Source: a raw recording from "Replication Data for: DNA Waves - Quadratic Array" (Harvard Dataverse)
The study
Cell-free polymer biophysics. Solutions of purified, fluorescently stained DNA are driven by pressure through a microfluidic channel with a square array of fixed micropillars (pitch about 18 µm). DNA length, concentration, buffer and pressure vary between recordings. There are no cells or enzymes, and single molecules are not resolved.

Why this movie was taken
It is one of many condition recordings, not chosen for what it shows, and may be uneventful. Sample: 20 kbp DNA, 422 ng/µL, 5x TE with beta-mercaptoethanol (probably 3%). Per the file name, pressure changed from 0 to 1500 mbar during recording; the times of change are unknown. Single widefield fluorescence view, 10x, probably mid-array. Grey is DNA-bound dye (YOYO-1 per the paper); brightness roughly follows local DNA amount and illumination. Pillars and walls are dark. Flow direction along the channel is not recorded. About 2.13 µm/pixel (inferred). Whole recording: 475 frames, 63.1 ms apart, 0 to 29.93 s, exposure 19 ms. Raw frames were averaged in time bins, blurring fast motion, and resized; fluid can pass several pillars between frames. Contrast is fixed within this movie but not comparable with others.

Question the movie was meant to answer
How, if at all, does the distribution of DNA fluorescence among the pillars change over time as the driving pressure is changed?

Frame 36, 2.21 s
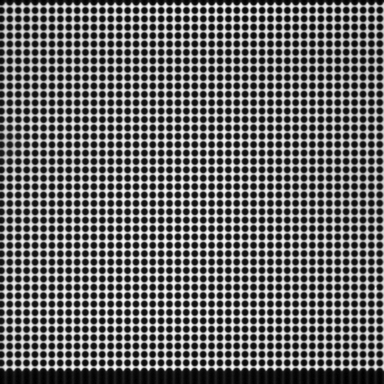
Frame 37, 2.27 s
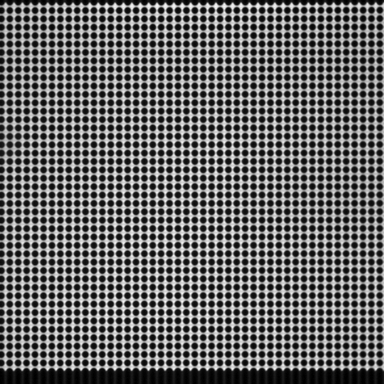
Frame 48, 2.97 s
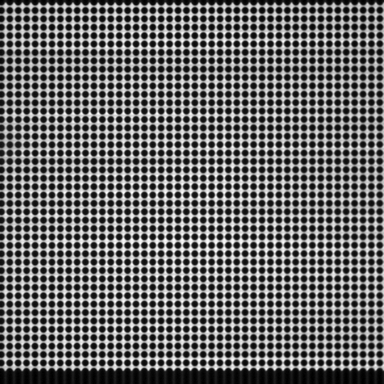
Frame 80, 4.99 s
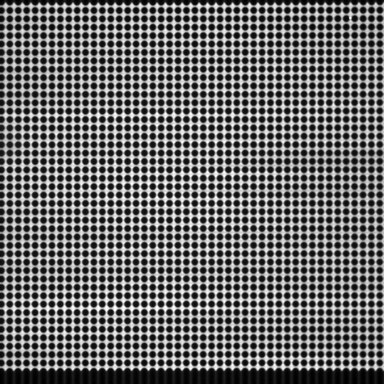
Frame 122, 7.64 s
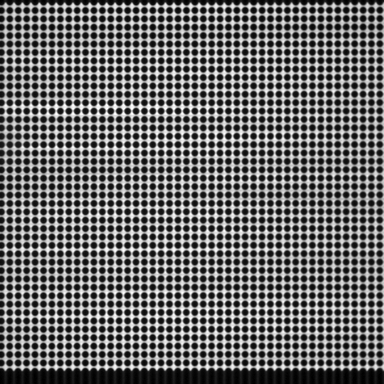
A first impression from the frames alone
Flow dims the DNA signal array-wide and reversibly, acting as a possible readout of chain stretch. The notes measure a loss of about 10% at 2.27 s, strongest in lane centres. It then holds at 6 to 7% overall for about 18 s and recovers as the flow slows. Local migration would redraw each gap but would not remove light from the whole view, and poorer solution could hardly fill the view that fast. Flow alignment of chains carrying a bound, oriented dye is the best guess. If so, ordinary unpolarised intensity reports molecular orientation, and intensity cannot simply be read as DNA amount in this system. The recovery also gives a rough curve: still below rest near 2 mm/s, about 97% near 1 mm/s, and about full by 0.3 mm/s. At 0.3 mm/s fluid passes a post in about 60 ms, less than the estimated 0.3 s relaxation. That relaxation time may therefore be too long, or the dimming may need strong rather than slight stretching. Incoming richer solution complicates the absolute level.

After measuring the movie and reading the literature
Flowing stained DNA dims by five percent
When concentrated stained DNA is suddenly pushed through a forest of tiny posts, the whole view loses about 8% of its glow within about 0.1 s and then stays about 5% dimmer, too fast and too even for washing out; strands lining up with the flow are the leading but untested cause.

The dye on this DNA lies roughly across the double helix. If chains line up with flow in the image plane, part of the dye points along the viewing axis and neither absorbs nor emits well. Does that explain the dimming when flow starts?

The two tests that would decide, polarised light and a control without DNA-bound dye, could not be run. What follows supports possibility, not proof.

The dimming is real. At onset, 1611 of 1611 lattice cells fall below rest in the main movie and 1611 of 1611 in the 2000 mbar movie; in steady flow 1603 and 1609 do. A light dropout at frame 6 reveals the hidden black level; the corrected loss is 8% at onset and 5% steady, rather than 10% and 6-7%. The 500 and 1000 mbar excerpts have no rest state and cannot test the net loss, though they share the lane dip.

The loss is strongest in throats and lanes (13% and 10%). Stray light over posts and wall falls too, so light is lost overall. It appears at once across the view, while simulated incoming fronts would leave clear differences. In a repeating array, what leaves one cell enters the next, so washing out in 0.1 s is unlikely; this step is inference.

Blurring or shifting the rest image does not remove light: the mean stays within 0.1%, and blur brightens the post centres, which in fact dim. But these effects matter for detail. A 0.06-pixel shift reproduces most of the brightening on one post shoulder, so I no longer read it as DNA moving there; blur may add a few percent to the throat dip. A one-frame step when flow begins to fall leaves room for some other pressure-linked change.

Alignment could give 25-30% at most, and 5-8% needs modest order. Equal loss at 1500 and 2000 mbar suits a saturating effect. The group's companion paper, the nearest one I opened, PMC10893274, sees polarisation rise with flow but does not, in the passages read, describe net dimming.

Several results go against the first reader. Brightness does not settle at rest: it overshoots, and rises to 1.029 in the 2000 mbar movie at nearly no flow, while in-line gaps stay dim in most or all cells. Richer or fresher solution is a likely reason. The startup undershoot may also reflect inflow, as the upstream side is about 1% brighter. The recovery curve and the relaxation-time argument therefore fail.

Verdict: fast, array-wide net dimming confirmed in 2 of 2 testable movies, smaller than stated; alignment about 50% likely and untested. The source paper could not be read. The dataset's polarisation-split recordings are the direct next test.

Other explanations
1. Focus blur or lattice shift (as the cause of the net loss under 5%). Tested in a check: Gaussian blur of 0.3-0.9 px leaves the cell mean at 1.000-1.001 and RAISES post cores (1.02 at 0.5 px), whereas cores fall to 0.948; a 0.061-px shift leaves the mean at 0.9999. For it: blur does lower throats and gaps (0.938 and 0.944 at 0.5 px), and harmonic ratio falls 5-6%, so it may supply a few percent of the throat pattern; the shift supplies most of the shoulder asymmetry.
2. Other pressure-linked chip or light-collection change, such as depth or optical coupling (about 20%). For: one-frame step at frame 329 (core +1.2%, throat +2%, mean +0.7%) and frame 249 of the 2000 mbar movie (mean +0.2%); in-chip pressure and speed fall together. Against: swelling should brighten; loss does not grow from 1500 to 2000 mbar.
3. Redistribution within cells as sole cause (about 10%). For: loss is uneven (lanes 10-13%, shoulders about +1%). Against: summed light falls. Depth-dependent light collection could weaken this.
4. Poorer solution flowing in (under 5%): no front.
5. Dye photophysics or tension-dependent binding (about 10%), untested. Bleaching has the wrong sign: rest drift is only -0.05%/s.
6. Lamp or camera (under 3%): frame-6 dropout is separate and absent from the 2000 mbar movie; the onset pattern is tied to posts.
7. Richer or fresher solution after about 18 s of pumping: about 60% likely for the end level above rest, not the onset.

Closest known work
NEAREST: PMC10893274 (opened in parts). Same: group, buffer, YOYO-1, quadratic array, polarisation near 0 at low flow and higher at high flow, dark low-DNA in-line gaps. Differs: lambda DNA; orientation read by polarisation ratio; fluctuations in brightness read as concentration; wave peaks tied to higher concentration and extension. Left as new: a fast net loss of unpolarised light at flow start, not found in the passages read.
PMC10603618 (opened by keyword): triangular pillars; intensity taken as local DNA concentration.
PMC9611613 (opened by keyword): DNA stretching and waves in DLD arrays; intensity used as DNA distribution.
PMC10671323 (opened by keyword): flow linear dichroism review; intercalators about perpendicular to the helix; fluorescence-detected LD exists. Same principle, with polarised light.
PMC4557362 (abstract only): force-dependent intercalator kinetics, basis of the untested tension rival.

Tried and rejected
Frame-difference plot in a check suffered integer wrap; redone in a check. Display percentages replaced by offset-corrected ones with a sensitivity range. Shoulder gain as proof of DNA redistribution: withdrawn, a 0.061-px shift reproduces the asymmetry; note that the shift was measured on fluid plus posts, so true post motion and uneven DNA cannot be separated. Startup undershoot as proof of orientation overshoot: withdrawn (upstream gradient). Recovery as a single brightness-speed curve: rejected below about 0.4 mm/s. Front search: none found, with simulated fronts as positive control. Speeds at 4-5 mm/s have correlation only 0.3-0.5. Absolute brightness of 500 and 1000 mbar movies not compared.
PROCESSING: averaging three raw frames conserves mean light and cannot make a lasting 5% loss; it limits onset timing to 63 ms bins and blurs texture. Resizing and fixed contrast cannot do so either; black-level subtraction inflates the percentage and is corrected. Clipping is too small. Main and 2000 mbar files are whole recordings; excerpting affects only the 500 and 1000 mbar files.
Literature searches for unpolarised dimming found none, in titles and abstracts of open papers only.

